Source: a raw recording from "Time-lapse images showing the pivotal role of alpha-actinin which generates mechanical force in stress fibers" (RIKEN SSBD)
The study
The authors express an shRNA against all four isoforms of the actin crosslinker alpha-actinin, or a non-targeting shRNA, in mouse C2C12 myoblasts. The collection holds confocal time-lapse of myosin IIA-GFP and LifeAct-mCherry in stress fibers, FRAP of GFP-actin on a stress fiber, and phase-contrast migration movies on fibronectin-coated glass or 2.3 kPa polyacrylamide gel.

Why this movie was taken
It is one of several recordings of a single-cell migration assay, made to compare knockdown and control cells on stiff and soft surfaces. This one shows knockdown cells (not knockouts), seeded sparsely on the soft gel and grown overnight. Grey is phase contrast, with no fluorescence, at 37 C and 5% CO2. There are 25 frames, 10 min apart, from 0 to 240 min; 0.441 µm per pixel, field 353 x 265 µm. No stimulus or drug is recorded. One of 7 focal planes (2 µm apart) is shown throughout. Contrast is fixed, so bright halos can clip; drift and background are uncorrected. Whole-field brightness changes are probably instrumental, and any stationary blurred rings or shading probably optical or out of focus (both inferred).

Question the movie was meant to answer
How do alpha-actinin knockdown myoblasts change shape and position over 4 hours on a soft gel, for comparison with control cells?

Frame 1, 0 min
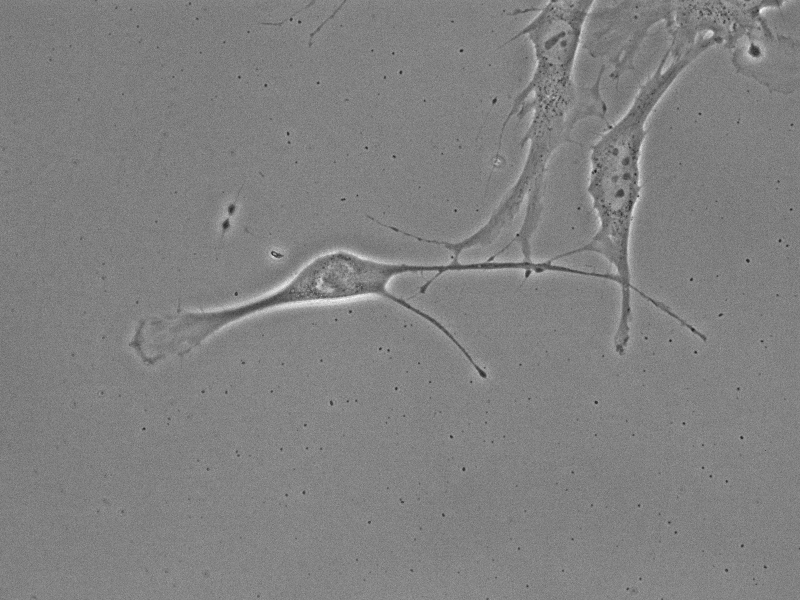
Mouse myoblasts crawl by pushing out a lamella with actin polymerisation, gripping fibronectin through integrin adhesions, and pulling the body and tail forward with myosin II. Alpha-actinin normally crosslinks actin filaments in stress fibers and near adhesions, helping myosin tension reach the substrate. These cells carry the shRNA against all four isoforms, and the 2.3 kPa gel offers little resistance to pulling, so the assay asks how they hold shape and move when both internal crosslinking and external stiffness are low.

At the start, the most isolated cell is already strongly polarised. It spreads a thin, ruffled-edged lamella at one end, while its thick, halo-rimmed body sits high around the nucleus. From the opposite side it trails two slender processes, roughly 60 and 140 µm long, giving a total span of about 250 µm. These are probably retraction tails that stay anchored because rear release lags, though exploratory protrusions are possible; one frame cannot tell. The longer process crosses branches of two flatter neighbours, whose nucleoli and granules are visible, so contact may hold it too. A tail this long is not by itself a sign of knockdown, because a non-targeting control cell on the same gel trails a process of similar length, about 135 µm. Direction of travel is not yet known.

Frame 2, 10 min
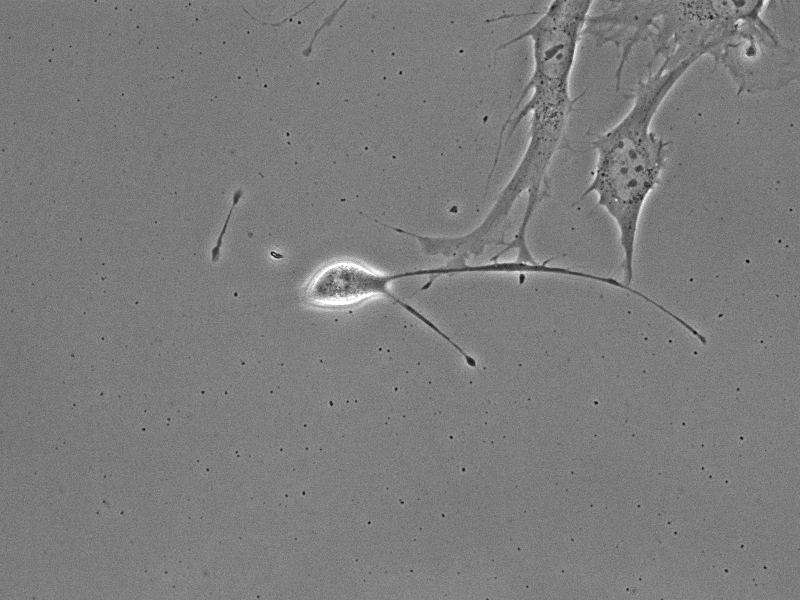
The isolated cell has lost its lamella side and rounded up. Within one 10 min interval the lamella and its stalk have gone, bringing that end in by about 75 µm, while the body has stayed near its old position and become compact, with a brighter halo that indicates thickening. The lamella's adhesions probably released and cortical tension, likely myosin-driven, pulled the material back, so this knockdown cell can evidently still shorten strongly. Early mitotic rounding is an alternative, as no chromosomes are resolved.

Both slender processes persist. The shorter one has straightened, consistent with tension, though its tip has moved about 8 µm inward; the longer one keeps its far tip in place. Calling them trailing tails was premature, because they have outlasted the supposed front.

Of the neighbours, one has spread a lamella along its thin branch, while the other has withdrawn its lower process by about 30 µm to where it meets the long process. Protrusion and retraction thus continue side by side.

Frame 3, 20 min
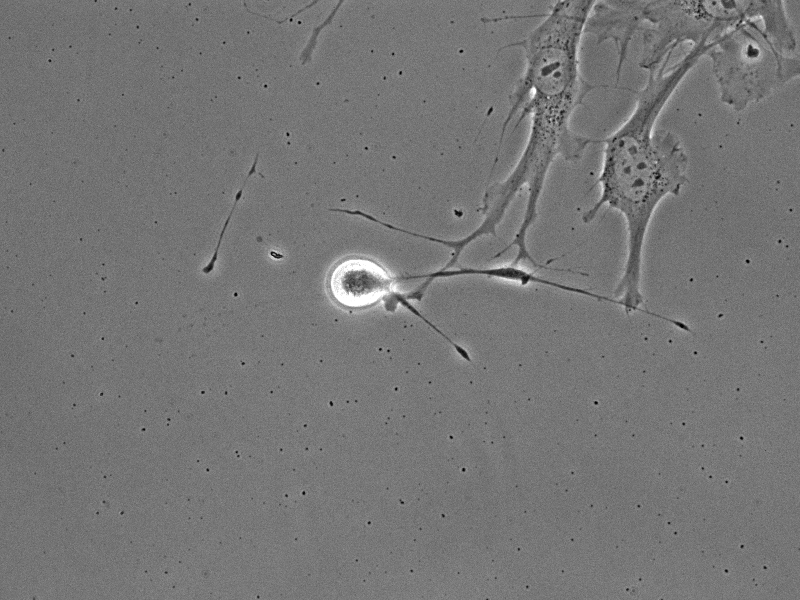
The isolated cell keeps rounding. Its free end has drawn in by another 9 µm or so toward the processes, and the body is now nearly spherical with a brighter halo, as expected if cortical tension outweighs weak adhesion. Mitotic rounding remains plausible, as chromosomes are unresolved. A small lamella has appeared near the base of the short process, probably from this cell, though a neighbour's branch ends close by.

The long process is straighter, and its far tip has slipped inward by about 9 µm, so that anchorage is yielding. It has thinned beside the body but swollen midway, where a neighbour's foot touches it, suggesting cytoplasm has collected there. The short process holds.

The neighbour's newly spread lamella has already collapsed into narrow branches, while one branch tip advanced about 13 µm; the other neighbour has widened a lamella beside its nucleus. A separate thin strand with no visible nucleus has lengthened from about 30 to 55 µm. It may be a motile cell fragment, but its origin is unclear.

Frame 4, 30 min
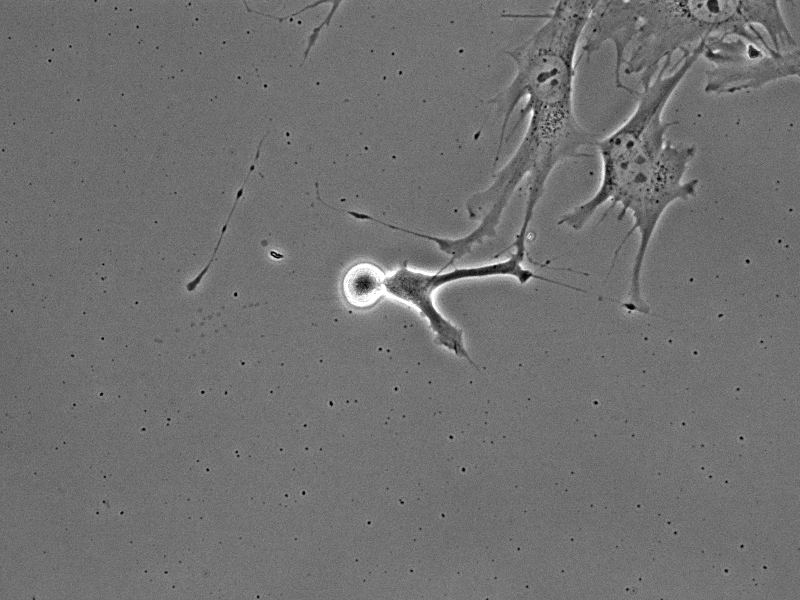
The isolated cell has redistributed much of its mass into the two processes, and cytokinesis is now the leading explanation for the preceding rounding. A smaller sphere, about 19 µm across versus roughly 26 by 22 µm before, joins a newly spread, granular body through a narrow neck. The neck could be a cleavage furrow, with one daughter already flattening along the retained processes while the other is still round. No two nuclei or sets of chromosomes are resolved, so contractile squeezing of cytoplasm through a constriction remains possible. The next frames should show whether the halves separate.

The long process has filled out as far as the first neighbour's foot, but beyond it only a fine thread remains. The swollen tip on that thread has been drawn in by about 24 µm and now sits as a compact dark bead at the second neighbour's foot. This end is therefore recoiling under tension, with its contents gathered into one bead rather than flowing back into the body. The short process has broadened and grown a ruffled lamella near its end.

The neighbour beside the long process widens its branch junction, while the nucleus-free strand lengthens at both ends to about 75 µm, suggesting adhesion and protrusion at opposite tips.

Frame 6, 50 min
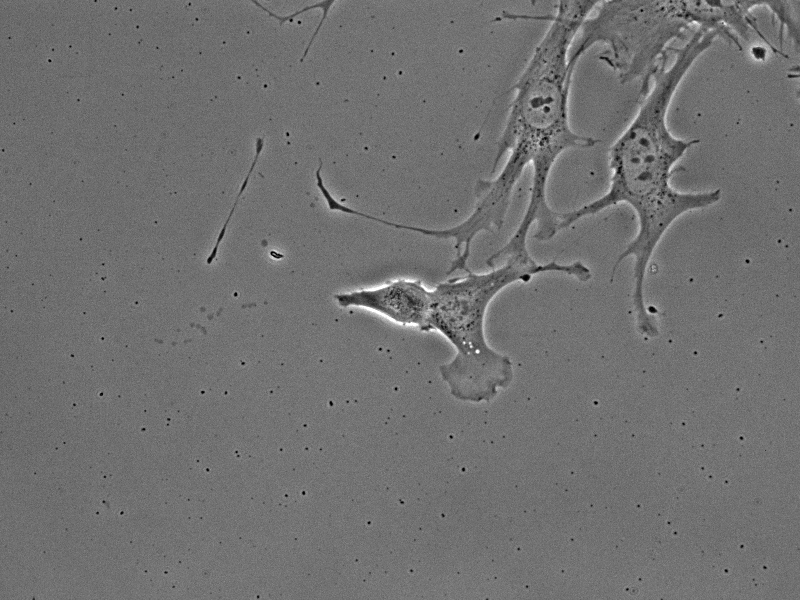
The dividing cell is respreading on both sides of its constriction, which strengthens the case for cytokinesis, although a narrow waist still joins the two bodies and no separate nuclei are clear. By 40 min the remaining sphere had flattened into an oval with small edge ruffles. By 50 min this probable daughter is a spindle about 40 µm long, pointing away from its sister. Mitotic exit probably lowers cortical tension and lets integrin adhesions rebuild.

The other side flattens along the retained processes. Its short process abruptly widens, after 40 min, from a ruffled tip into a lamella about 32 µm across. Phase-bright vesicles gather behind it, possibly macropinosomes from ruffling. So broad protrusion remains possible despite the knockdown.

The far end of the long process appears to have been shed. Its fine thread is no longer visible by 40 min, and the dark bead stays behind, rounded, against the second neighbour's foot, so the thread probably broke before the bead could be pulled home.

The neighbour beside the long process shifts its nucleus about 12 µm toward the pair. The other neighbour trades its small spikes for a few arms with smooth arcs between, suggesting edge tension. The nucleus-free strand shortens from about 75 to 58 µm, so it can retract as well as extend.

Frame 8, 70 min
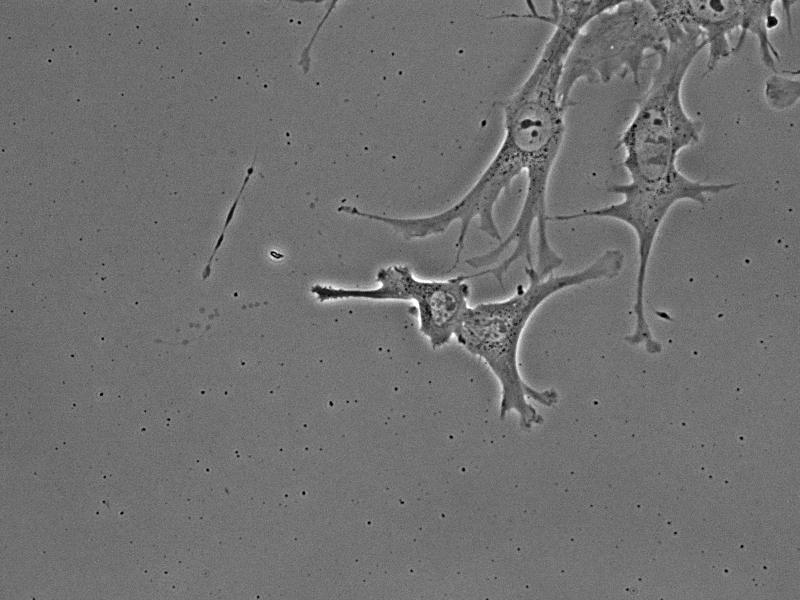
Cytokinesis is now well supported: a nucleus with dark nucleoli is clear in the spindle-shaped daughter, and a fainter one is visible in its sister, as expected once nuclear envelopes re-form. The sisters still touch at a narrow junction, so abscission cannot be judged.

Instead of separating, both bodies shift about 17-21 µm together, mostly after 60 min. They move mainly along the sister's longer process, which itself lengthens about 15 µm, rather than toward her lamella, so adhesions along that process probably pull on the pair. The lamella advances about 14 µm by 60 min, then splits into two narrow ruffled arms. The bright vesicles fade, consistent with macropinosomes shrinking. The first daughter ruffles at its flanks and stretches a slim process the opposite way.

The neighbour beside them withdraws its hooked branch tip, broadens that branch's base into a lamella, and moves its nucleus another 11 µm or so toward the pair. The bead left from the mother's long process stands clear of the second neighbour's foot by 60 min as a short dark rod, evidently a separate fragment. The older nucleus-free strand, shortened to about 50 µm, then advances at one end as the other retracts, so it can shift without a nucleus.

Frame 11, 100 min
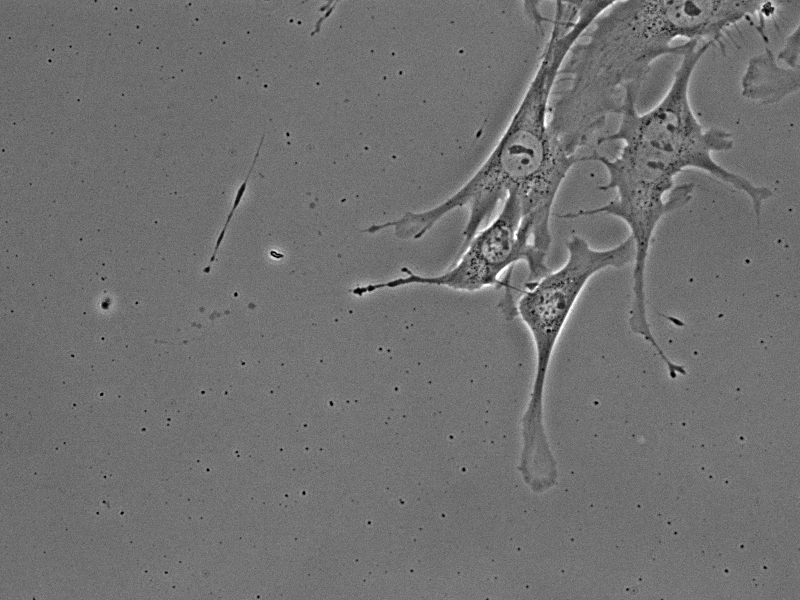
The sisters first travel on together and only in the last 10 min pull apart, mainly because the spindle-shaped daughter turns into a new direction. Between 70 and 90 min their nuclei stay about 24-27 µm apart while both shift about 15 µm the same way; by 100 min the gap is about 36 µm. The spindle-shaped daughter has repolarised: ruffles appear by 80 min on its side facing the neighbours, a protrusion pushes between a neighbour's branches by 90 min, and its nucleus then follows, about 20 µm in the last 10 min. Its former leading process becomes a tail, thinning into a beaded strand as its tip retracts about 18 µm overall.

The sister replaces two narrow arms with one stalk ending in a broad lamella, whose tip advances about 28 µm, mostly after 80 min. Yet her nucleus moves about 24 µm toward the other process, which fans out onto the second neighbour's leg, so that arm probably provides the effective traction. The diverging pulls could have broken the sisters' broad contact, still present at 90 min. Only a thread about 15 µm long remains between the bodies, either an intercellular bridge or a retraction fibre, so abscission is unresolved.

The two neighbours make contact through short processes, while a broad, faintly striated lamella advances between them.

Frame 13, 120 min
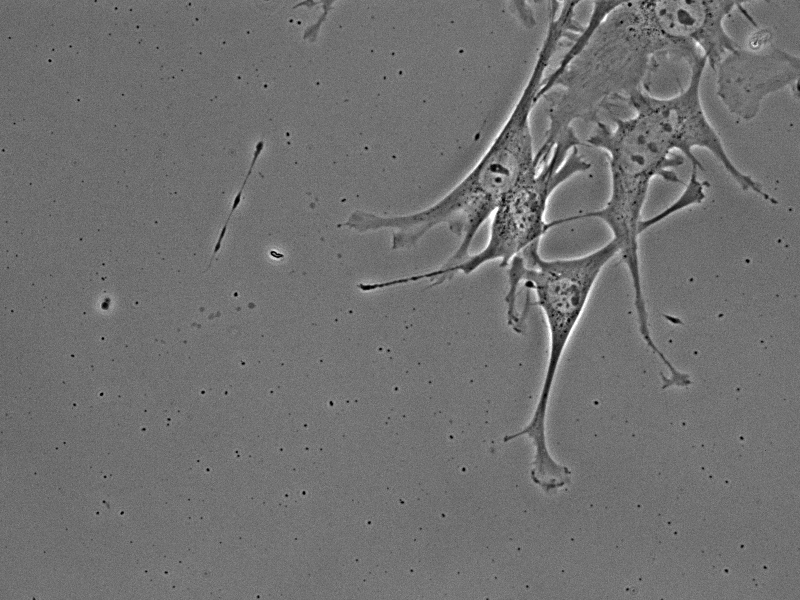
The sisters have now parted, since the thread between them stretched to about 20 µm by 110 min and is absent at 120 min. That fits abscission or a snapped retraction fibre; no midbody is resolved to tell which.

The spindle-shaped daughter keeps crawling among the neighbours, its nucleus advancing about 18 µm to lie beside a neighbour's nucleus. Its tail tip stays nearly fixed while the beaded tail straightens and thins, as expected if the body pulls against a lingering rear adhesion.

The sister seems to push its upper process across the second neighbour's leg, fanning about 40 µm beyond by 110 min, then collapsing to a narrow arm with a ruffled tip. A branch of that neighbour could look similar. At its opposite end the lamella narrows, retreats and re-advances about 9 µm, so competing fronts leave its nucleus only about 7 µm displaced.

The first neighbour moves its nucleus about 15 µm toward its widening, advancing leg, and the short contacts between neighbours separate by 110 min.

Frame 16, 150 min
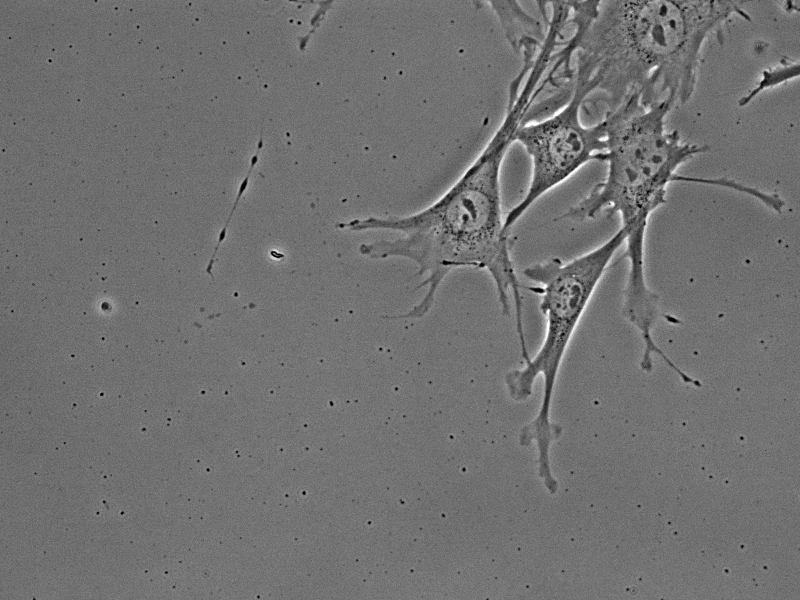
The spindle-shaped daughter frees its rear and crawls on into the cluster. Its nucleus advances about 9 µm by 130 min, then about 13 µm in each later interval, until short links join it to the second neighbour. The tail tip holds until 130 min, then snaps in by about 30 µm by 140 min, so stored tension probably broke a lingering adhesion. By 150 min a dark rod about 18 µm long lies on or under the first neighbour, apparently separate from the daughter's new, pointed tail. If it was shed, the older nucleus-free strand might have arisen similarly, though a hidden thread could still connect it.

The first neighbour moves its nucleus about 21 µm the opposite way, while its front splits into several arms. It probably also owns the process that reaches the sister's stalk by 140 min.

The sister barely moves its nucleus, about 2 µm. Its foot narrows by 140 min and re-spreads only small flanges, and its upper arm fans out at 130 min, then collapses, so repeated protrusion yields no net travel. Where the first neighbour's process touches its stalk, a new side lamella, probably the sister's own, opens at 140 min and is a distinct fan by 150 min. The second neighbour widens its thin leg into a lamella.

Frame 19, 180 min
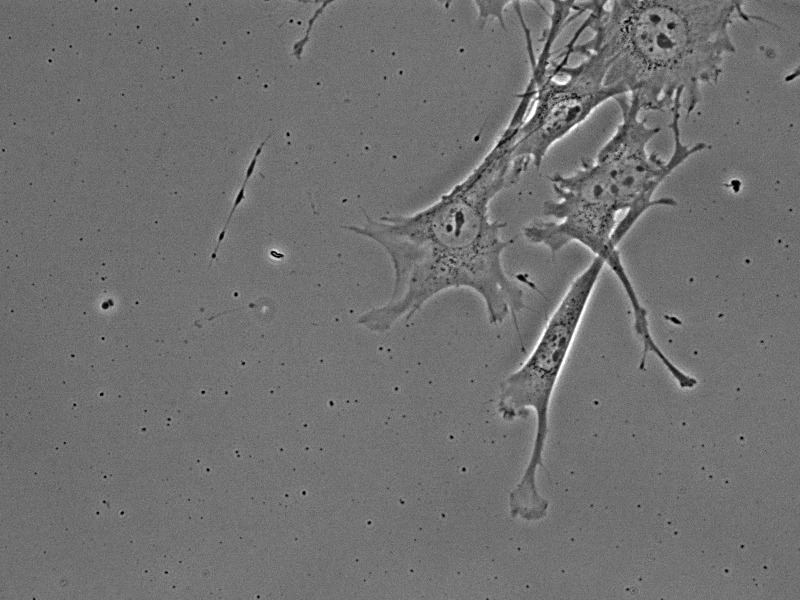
The sisters now leave the cluster centre in opposite directions, and one finally turns protrusion into travel. The sister near the outer edge does so only after a failed reach: its foot extends about 12 µm by 160 min, recoils about 16 µm by 170 min while spreading into a broad lamella, then reaches out again by about 15 µm. Its nucleus advances about 15 µm in that last 10 min (about 23 µm overall), as expected when firmer front adhesions let contraction pull the body forward. A side arm from its stalk also persists and spreads into a ruffled lamella by 180 min. Its upper arm still visibly crosses the second neighbour's leg.

The spindle-shaped daughter briefly thickens at 170 min, pulling its tail into a beaded strand about 40 µm long. The strand is gone by 180 min, as the cell elongates along the first neighbour's process. The dark rod vanished as this tail pulled free, so the rod was probably the tail's hidden end rather than a shed piece.

Shedding does occur elsewhere. A slender arm beside the second neighbour beads on a fine thread by 160 min, and by 170 min only an isolated remnant is left, which then compacts. That neighbour's nucleus moves about 15 µm, breaking contact with the daughter. The first neighbour merges its arms into a concave-edged lamella, and its nucleus shifts only about 8 µm.

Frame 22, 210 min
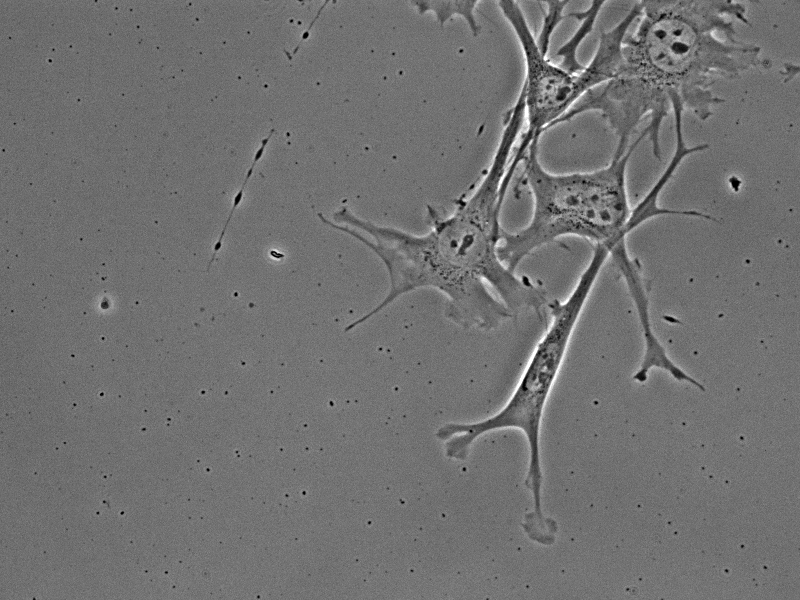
The sister keeps crawling outward, but its front splits and its advance slows, probably because two leading arms pull the body in different directions. The ruffled lamella on its flank grows into a side arm that extends about 30 µm. The older foot thins by 200 min as its tip reaches about 11 µm farther out, then re-spreads there. The nucleus moves about 10 µm, mostly before 200 min.

The second neighbour spreads toward the first, touches it by about 190 min and shifts its nucleus about 15 µm the same way. Its ruffled edge then becomes smooth, concave arcs, as expected if contractile tension spans anchored arms.

The first neighbour abandons the front described at 180 min: that foot narrows into a strand by 190 min, while new lamellae spread on other sides, one apparently reaching the sister's flank. Its nucleus moves only about 8 µm.

The spindle-shaped daughter moves its nucleus about 11 µm, then stalls after 200 min. The nucleus-free strand stays beaded and nearly immobile.

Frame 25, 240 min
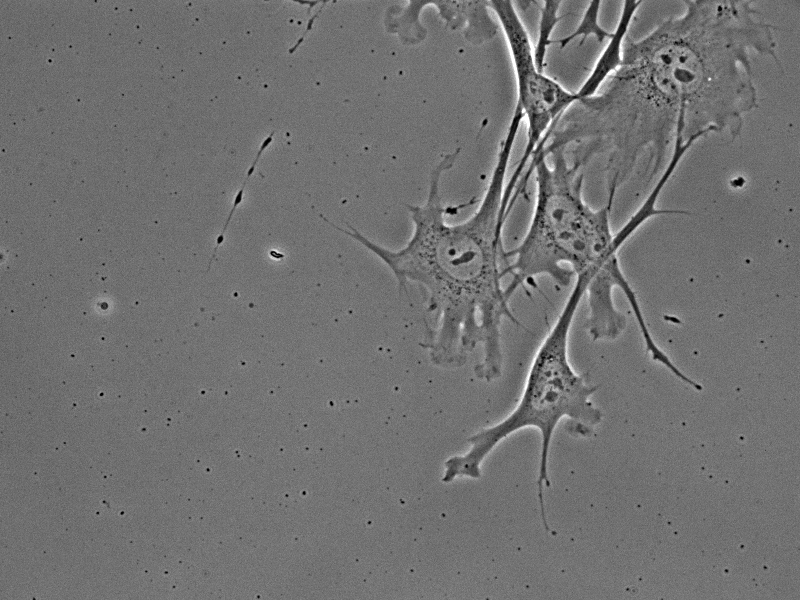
Most cells keep replacing their fronts rather than travelling far. The first neighbour withdraws its broad outer arm mainly between 220 and 230 min, leaving a tapered arm and thin fibres, and its lower strand is nearly gone by 240 min. Its opposite lamella advances about 20 µm in fingers and its nucleus shifts about 7 µm that way, as expected if adhesion and traction moved to the new front.

The sister's older foot collapses by 220 min, pulling in about 20 µm, then regrows as a thin process. A lamella opens on its other flank, but its nucleus moves only about 5 µm.

The second neighbour spreads a foot beside its thinning leg. Two nuclear outlines now seem separable, suggesting a binucleate cell or overlapping cells. A flat cell beyond it advances its lamella about 20 µm to meet it.

The spindle-shaped daughter stays stalled. Protrusion, retraction and division thus persist despite knockdown, but whether this instability differs from normal requires control cells.

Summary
These alpha-actinin knockdown myoblasts polarise, protrude, contract and divide on the soft gel, changing fronts often. At 0 min one cell stretches about 250 µm between a lamella and two long processes. By 10 min it withdraws about 75 µm of that lamella side and rounds, probably for mitosis. At 30 min it narrows at a neck, and by 70 min nuclei are visible in both halves, which supports cytokinesis. The tip of its long process is drawn in as a bead, then left behind as a fragment (30–60 min). The sisters shift together until 90 min, diverge by 100 min, and their last visible link is gone by 120 min. Actin-driven protrusion and myosin tension probably power this, since tails thin under load and snap in once anchorage yields (130–140 min). The sister extends and collapses arms with almost no nuclear movement from 120 to 150 min, before its nucleus follows its foot outward (170–180 min). The spindle-shaped daughter enters the cluster and stalls after 200 min. Neighbours repeatedly replace lamellae with strands and concave edges through 240 min, and the first neighbour travels far, mostly before 150 min.

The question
The knockdown cells change shape within 10–20 min and still translocate. From 0 to 240 min, nuclear net displacement is about 104 µm for the first neighbour (84 µm of it by 150 min) and 31 µm for the second. From 100 to 240 min it is about 70 µm for the spindle-shaped daughter and 35 µm for the sister. Fixed debris barely moves, so drift is negligible. Each cell alternates travel with stalls. In two non-targeting control recordings on the same gel, one cell in each moved its nucleus about 58 and 62 µm net over 240 min, within the knockdown spread, and these controls also show tails over 100 µm, split fronts and shed remnants. The answer is partial: shape and position are clear, but cells are few, touching and sometimes dividing, and protein levels are not shown, so no effect can be assigned to knockdown from these recordings.

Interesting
1. The dividing cell keeps long processes while rounding (10–30 min), and one half spreads along them. A second knockdown recording shows another cell dividing with its processes retained, so this recurs. In other cells, daughters respread along retraction fibers that preserve the mother's footprint [PMC7614879]; guidance here is a guess. Label chromosomes and paxillin, cut one process by laser, and compare dividing controls.

2. Cells leave nucleus-free pieces behind. The mother's long process loses its tip (30–60 min) and a slender arm beside the second neighbour breaks off (160–170 min); both remnants then stay nearly still. An older strand behaves differently: it lengthens from about 30 to 75 µm (10–30 min), shortens, and shifts back and forth with little net travel. It may be a similar fragment with its own actin machinery, but its origin was not recorded. A control cell also sheds two arms, so shedding is not specific to knockdown. Stain DNA and membrane, image LifeAct, and compare shedding rates.

3. The second neighbour seems to hold two nuclei (240 min, perhaps already 100 min). Failed cytokinesis, fusion or overlap could explain this, and one cell proves nothing about knockdown. Confidence is low. Use nuclear and membrane labels, follow lineages, and count binucleate cells in both conditions, with rescue.

